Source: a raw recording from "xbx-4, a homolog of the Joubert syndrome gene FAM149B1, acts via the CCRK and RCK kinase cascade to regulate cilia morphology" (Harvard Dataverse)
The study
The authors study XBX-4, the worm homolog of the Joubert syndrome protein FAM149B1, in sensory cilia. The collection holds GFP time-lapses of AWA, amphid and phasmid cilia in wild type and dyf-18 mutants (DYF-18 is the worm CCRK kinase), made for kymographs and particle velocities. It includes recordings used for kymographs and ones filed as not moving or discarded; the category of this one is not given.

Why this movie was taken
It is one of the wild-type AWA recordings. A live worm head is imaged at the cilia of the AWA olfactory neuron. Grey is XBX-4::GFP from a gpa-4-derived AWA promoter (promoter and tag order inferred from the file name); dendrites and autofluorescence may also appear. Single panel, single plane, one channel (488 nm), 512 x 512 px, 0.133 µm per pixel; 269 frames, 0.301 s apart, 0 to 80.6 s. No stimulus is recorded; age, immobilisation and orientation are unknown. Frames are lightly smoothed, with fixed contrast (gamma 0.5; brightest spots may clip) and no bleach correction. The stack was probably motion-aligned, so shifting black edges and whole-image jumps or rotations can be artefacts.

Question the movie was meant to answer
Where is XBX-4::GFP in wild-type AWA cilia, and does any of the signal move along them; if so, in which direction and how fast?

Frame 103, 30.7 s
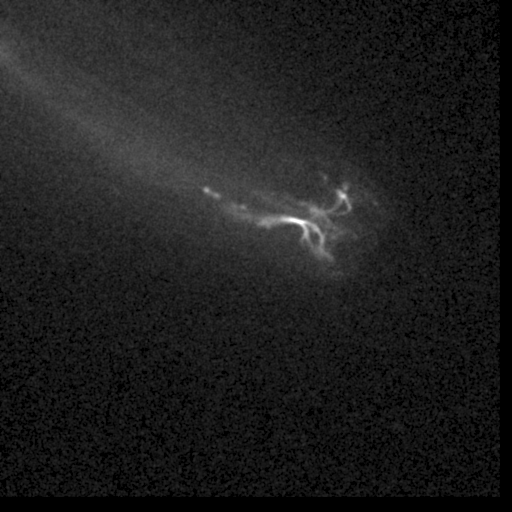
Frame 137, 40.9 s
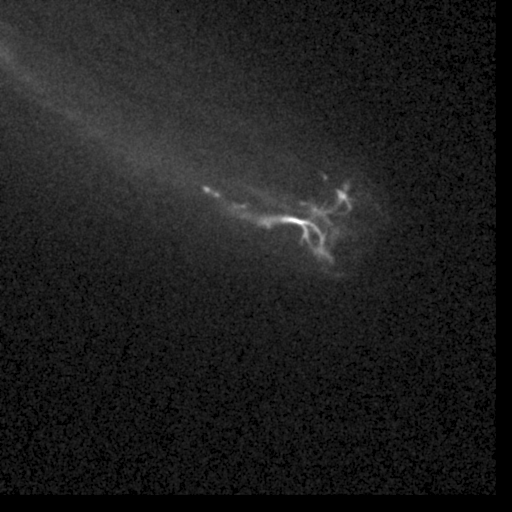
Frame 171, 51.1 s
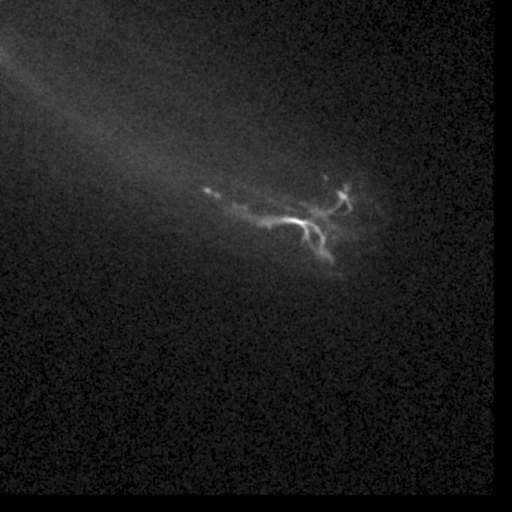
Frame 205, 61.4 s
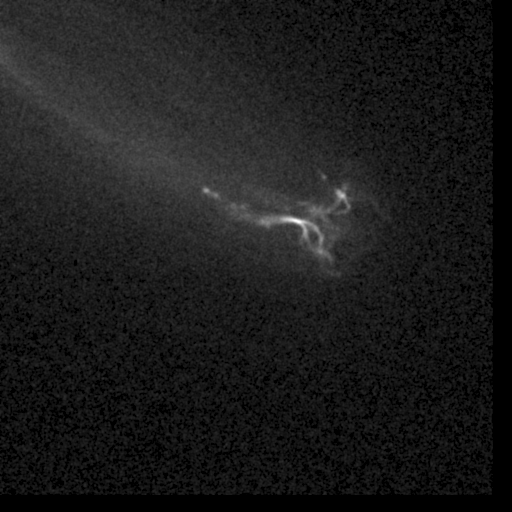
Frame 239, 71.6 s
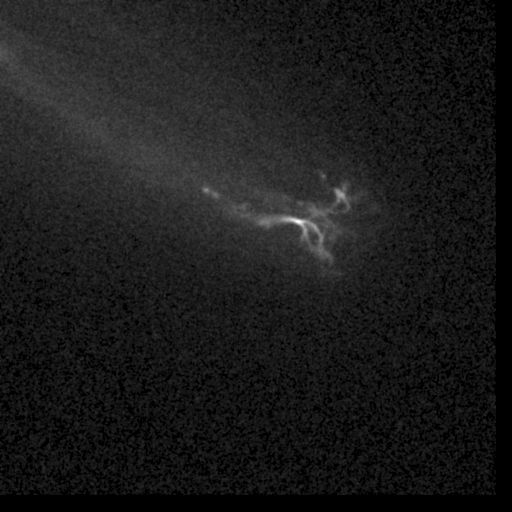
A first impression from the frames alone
XBX-4::GFP patches travel only toward the branches; no return is resolved. The notes record eight weak tracks over 1 to 2 µm at 0.66 to 0.76 µm/s, all from the rear of the trunk toward the fork, with no consistent track back. A cilium at steady state must recover or lose what it delivers. XBX-4 may therefore leave its trains in the trunk or at the fork and return by diffusion, or return in loads too small or too closely spaced to resolve. A large standing pool with a small directed input fits a cargo that is delivered and released better than a permanent train subunit, but that is inference. Patch contrast is only a few percent, so missing retrograde signal is weak evidence of absence.

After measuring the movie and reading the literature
Cilium protein patches seen moving outward only
In the stalk of one worm smell-neuron cilium, bright patches of the Joubert-syndrome-related protein XBX-4 move outward at about 0.7 µm per second, and planted-particle tests show that inward patches of the same size and speed would have been noticed but were not, while faster, smaller or diffusing return traffic cannot be ruled out.

The tests that would settle the mechanism could not be run: no IFT marker, no bleaching experiment, no raw unclipped data, and the source paper could not be opened. What follows is about visible movement.

AWA is an olfactory neuron with a branched cilium, and XBX-4::GFP forms a bright standing pool in its stalk. The first reader saw faint patches moving from the rear of the stalk to the fork and none coming back. In this one cilium the pixels agree. Frames 131-269 hold a sharp outward speed peak at 0.65-0.7 µm/s, far above a shuffled null, while the inward score stays inside the null. Above 2.5% contrast there are eight outward tracks and none inward; above 2%, eleven and one. All six overlapping time blocks agree. Earlier frames say little because the mid-stalk is clipped and the image steps near frame 127.

Planted inward particles show what could have been missed. At 0.7 µm/s, 5% loads were found in 12 of 12 runs. At 1.2 µm/s, nearer to known worm retrograde speeds, 5% loads were found in half by the strict rule. By a looser rule, an equal-flux return at 1.2 µm/s was noticed in 8/8, 7/8 and 5/8 runs for equal, half and quarter loads. So a return of equal size and speed is excluded here; a faster or finely divided one is not.

Repetition is modest. One dyf-18 mutant cilium shows strong outward movement at 0.6 µm/s, with 13 outward and no inward tracks above 3% contrast, but 20 and 5 above 2.5%. One wild-type cilium is biased outward but has many inward candidates (9 against 13) and does not exclude a return. Two wild-type movies show little or no bias, and one mutant movie is unusable. I read the fast inward candidates as flicker, since they have no speed peak, but that is a judgement. One-way movement is therefore not shown for wild-type AWA in general.

Registration, averaging across the stalk width, smoothing and clipping affect both directions alike, so they could hide a return but are unlikely to make a constant-speed outward track.

The best explanation is delivery on anterograde IFT trains with a diluted return. The carrier is inferred from speed, the route is open, and release at the fork is untested: branch direction is unresolved and a few tracks seem to continue past it. The nearest opened precedent is Chlamydomonas, where trains split before returning and kinesin-II diffuses home (PMC5662288). The authors deposited kymographs and velocities for these cilia, so movement itself is theirs. What may remain new is a directional asymmetry for XBX-4 in one wild-type stalk.

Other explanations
1. XBX-4 returns on retrograde trains that are fast, small or numerous: about 50%. For: trains split into several retrograde trains in Chlamydomonas (PMC5662288); at 1.2 µm/s 5% loads are missed in half of runs by the strict rule, quarter loads in 3 of 8 by the loose one; weak fast inward tracks in dyf-18_025 and wt_075. Against: those fast inward scores show no speed peak and rise towards near-instant speeds, as common flicker would.
2. Release and diffusive return: about 30%. For: no inward signal at 0.7 µm/s; kinesin-II returns this way in Chlamydomonas. Against: no positive evidence.
3. A detection limit that would hide any protein's return: overlaps 1; untested without an IFT marker.
4. Drift, alignment, clipping or bleaching artefact: about 4%. Against: one constant speed along the path after shift regression, similar speed in two differently oriented worms, no reason for a direction. The null and time blocks do not favour it.
5. Delivery ending at the fork: untested. A few tracks seem, by eye, to pass it near frames 150-170.

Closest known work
Nearest opened: PMC5662288 (passages). In Chlamydomonas, kinesin-II rides anterograde trains and returns by diffusion, while trains split at the tip into several retrograde trains. Same: outward tracks without matching inward ones. Differs: organism, protein, single-train bleaching assay. What is left as new: this asymmetry for XBX-4 in one wild-type AWA stalk, unless the unread source paper has it.
PMC11593760 (passages): same laboratory; AWA IFT measured only in the proximal stalk from kymographs. No directional AWA numbers in the passages read.
PMC11043347 (passages): C. elegans single molecules; kinesin-II and tubulin on anterograde trains with diffusive phases.
PMC3555793 (opened): IFT components and motors move both ways at about 0.4 µm/s in mammalian cells.
PMC9391949 and PMC13126320 (passages): XBX-4 pathway genetics and behaviour; no XBX-4 transport in the passages read.

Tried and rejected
High-pass kymographs without per-frame regression: swamped by jitter and the frame-127 step. Branch direction: unresolved. Frames 1-80: clipped, weak bias. Fast inward tracks in wt_075 and dyf-18_025: read as common flicker because the score rises to 2-3 µm/s without a peak; this is a judgement, not a proof. Fine speed curves and planted particles were not run for wt_058, wt_091 and dyf-18_041. Temporal aliasing: a 1.2 µm/s load moves 2.7 px per frame, well below patch spacing. The two calibrations disagree on patch contrast (5-6% in a check, 8%).

